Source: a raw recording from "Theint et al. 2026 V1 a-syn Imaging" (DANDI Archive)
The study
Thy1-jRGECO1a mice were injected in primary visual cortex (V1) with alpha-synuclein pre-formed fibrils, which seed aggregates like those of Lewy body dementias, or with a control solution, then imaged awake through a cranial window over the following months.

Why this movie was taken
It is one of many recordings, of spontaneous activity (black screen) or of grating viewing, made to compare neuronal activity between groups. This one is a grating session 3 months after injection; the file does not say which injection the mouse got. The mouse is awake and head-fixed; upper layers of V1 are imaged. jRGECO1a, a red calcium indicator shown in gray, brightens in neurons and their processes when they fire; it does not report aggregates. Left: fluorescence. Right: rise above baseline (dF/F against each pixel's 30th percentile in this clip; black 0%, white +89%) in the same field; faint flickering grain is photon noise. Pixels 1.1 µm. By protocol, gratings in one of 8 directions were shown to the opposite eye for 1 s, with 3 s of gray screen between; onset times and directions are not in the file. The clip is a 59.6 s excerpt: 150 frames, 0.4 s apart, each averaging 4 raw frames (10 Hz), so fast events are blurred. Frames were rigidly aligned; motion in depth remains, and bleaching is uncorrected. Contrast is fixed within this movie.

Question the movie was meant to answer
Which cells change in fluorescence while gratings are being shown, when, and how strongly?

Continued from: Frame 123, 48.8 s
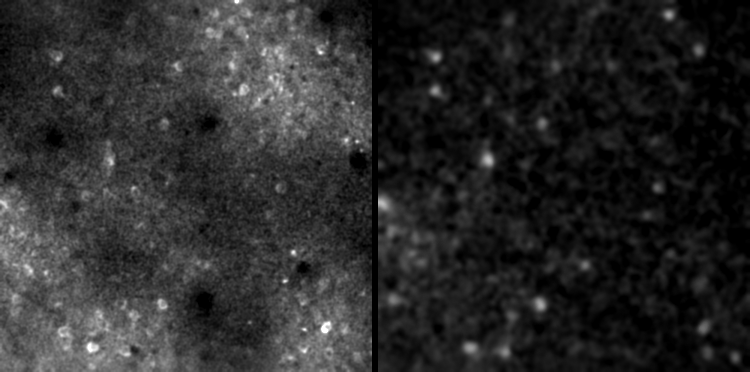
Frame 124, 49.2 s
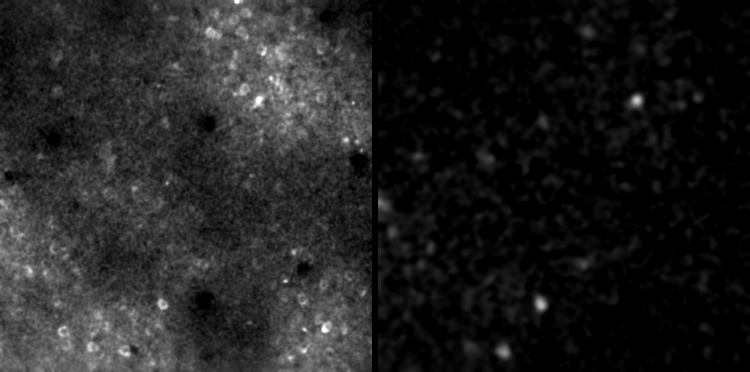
The staged recruitment collapses within 0.4 s, leaving two neurons still active and one newly bursting. The vessel cell's neighbour stays strongly raised and a lower-left neuron holds its level, both against a darkening background, so continued spiking is likely. In the upper-right region, a neuron near baseline at 48.8 s is now one of the strongest cells in the field, too compact and isolated a rise for a general focus shift to explain easily.

The upper-left pair and the right-of-centre cell are near baseline, while the left-edge cell is weaker. The left-middle neuron falls from strong to faint, and its sharp outline blurs. Neuropil drops broadly by several percent, but fixed bright spots and the fine texture of the field keep their contrast, so these abrupt falls are mostly real. They are also what an indicator that halves in well under 0.4 s should show once spiking stops.

The late upper-right burst could be a delayed part of the same grating response or independent firing; its timing alone cannot decide.

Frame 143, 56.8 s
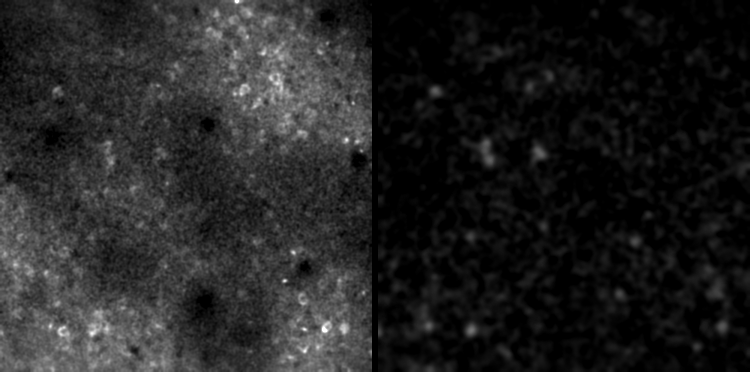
The network keeps firing in small, shifting groups, with no recruitment like that at 36.0 s. The neuron just left of the lower-central vessel strengthens to 49.6 s. At 50.0 s an upper-central and a left-middle neuron reach or near the top of the range together; both are still raised at 50.4 s, with several upper-right cells.

The neuron beside the lower-central vessel bursts three times: at 51.2-51.6 s, at 54.4 s alongside a bottom-right cell, and at 56.0-56.4 s. It returns to near baseline between bursts, so spiking paused. They start about 3.2 and 1.6 s apart, so one fixed delay after grating onset cannot explain all three.

An upper-left neuron is raised at 49.6-50.0 s and 51.6-52.0 s, then fires hardest at 53.2-53.6 s (about +80%). It is quiet by 54.4 s and weakly up at 56.8 s, when left-middle, central and lower-left cells join modestly.

The 51.6 s group fits the 4 s rhythm, but near-silence at 55.6 s and only weak rises at 56.8 s give it little support. Neuropil falls at 52.8 and 55.6 s without a change in the field's texture, so reduced input is the likelier reason.

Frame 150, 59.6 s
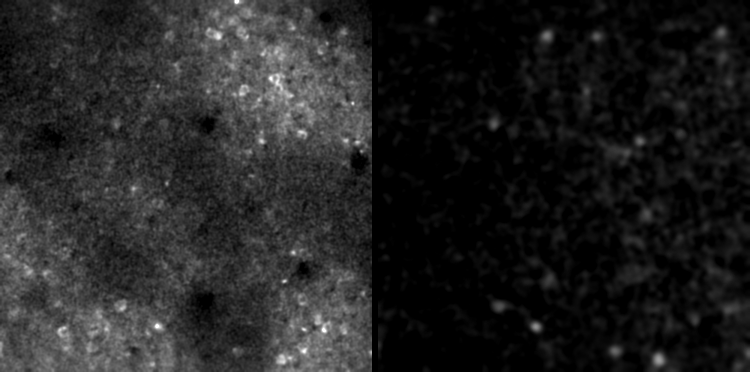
The network stays sparse, with firing passing between small groups until a modest, scattered group appears at the end. A left-middle neuron and a central one stay raised to 57.2 s and are quiet by 57.6 s, when weak signal appears just below and between them. There, two sites build from 58.0 s and are strongly up at 58.4 s, one with a short extension that could be a dendrite or an adjacent cell. The right-side neuron fires at the same time. All are weaker by 58.8 s, consistent with brief bursts and calcium clearance.

After a lull at 59.2 s, neurons at the top right, the bottom right and beside the lower-central vessel rise at 59.6 s. This fits the 4 s rhythm.

Over the minute, cells burst individually and sometimes in loose groups, but many keep their own time within a 4 s cycle: about half of the active sites do so more consistently than chance, each at its preferred delay. The same mouse before a black screen shows no such rhythm, so gratings very probably drive part of this activity. Off-rhythm bursts show that they do not drive all of it, and nothing here identifies the mouse's injection.

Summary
In this awake mouse's visual cortex, upper-layer neurons, probably mostly excitatory pyramidal cells, fire sparsely: spikes admit calcium, jRGECO1a brightens, and the signal fades as calcium is cleared. Most strong rises last one or two frames (0.4-0.8 s), but some neurons keep spiking for a second or more. A right-side neuron was at or near the top of the range at 2.8-4.0, 6.0, 23.2, 28.4 and 35.2-35.6 s. A lower-left neuron was saturated at 36.0-36.8, 41.2-41.6 and 44.0-44.8 s.

Activity moved among small, changing sets of cells, with looser groups near 19.6, 23.6, 27.6, 32.0, 36.0 (the largest) and 48 s and comparable small ones at 0.0, 3.2 and 12.4 s. Onsets were staggered and members changed. Near-silence followed some groups, as at 39.2 s. Diffuse neuropil lifts and drops of up to about 9% accompanied many changes; fixed bright spots and fine texture held steady, so large depth motion is unlikely.

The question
Largely. Among 122 active sites, about half keep a preferred time within a 4.0 s cycle (58 at p<0.05, about 6 expected by chance). Responses in odd and even cycles agree at 4.0 s (median correlation 0.37) but at no other period tested, and the same mouse before a black screen shows no such rhythm. The mean brightness of the field has no comparable rhythm, arguing against stray screen light. Gratings therefore very probably drive many of these cells. Preferred times cluster at two points about 2 s apart: the cell beside the lower-central vessel fires mainly near 3.6 s of the clip's 4 s cycle, the upper-left neuron and the cell just left of that vessel near 1.2-1.6 s. Which follows grating onset is unknown. The strongest rises reach at least +89%, where the display saturates, so peaks are underestimated. Responses are irregular from cycle to cycle, perhaps through direction tuning, and off-rhythm bursts also occur. Without onset times and directions, neither delay nor tuning can be given, nor any effect of injection.

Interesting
1. Some compact bright spots, such as the lower of the pair near the lower-right vessel, persist from 0.0 to 59.6 s with almost no dF/F (at most about +15%); the upper one rises to about +46% and belongs to something active. The inert ones could be lysosomal jRGECO1a, known from other work (PMC4846379, PMC6181368), or lipofuscin; they are not evidence of aggregates. Persistence is fairly certain, identity is not. Test: emission spectra, then lysosomal and aggregate staining.

2. The lower-left neuron and a left-middle neuron about 170 µm away repeatedly fire together (36.0, 41.2, 44.8 s; correlation 0.66 over the minute). They could share a preferred direction, arousal drive or common input. Repetition is fairly certain, the cause is a guess. Test: stimulus and running records, repeated sessions, and comparison across injection groups.

3. Activity passes between neurons about 20-30 µm apart, as on the left at 32.0-32.4 s, with the field in register to well under a micrometre. This could reflect staggered shared input or local connections, though small depth shifts could still swap cells in and out of focus. Confidence is low. Test: fast volumetric imaging with a calcium-independent marker, then targeted stimulation of single cells.

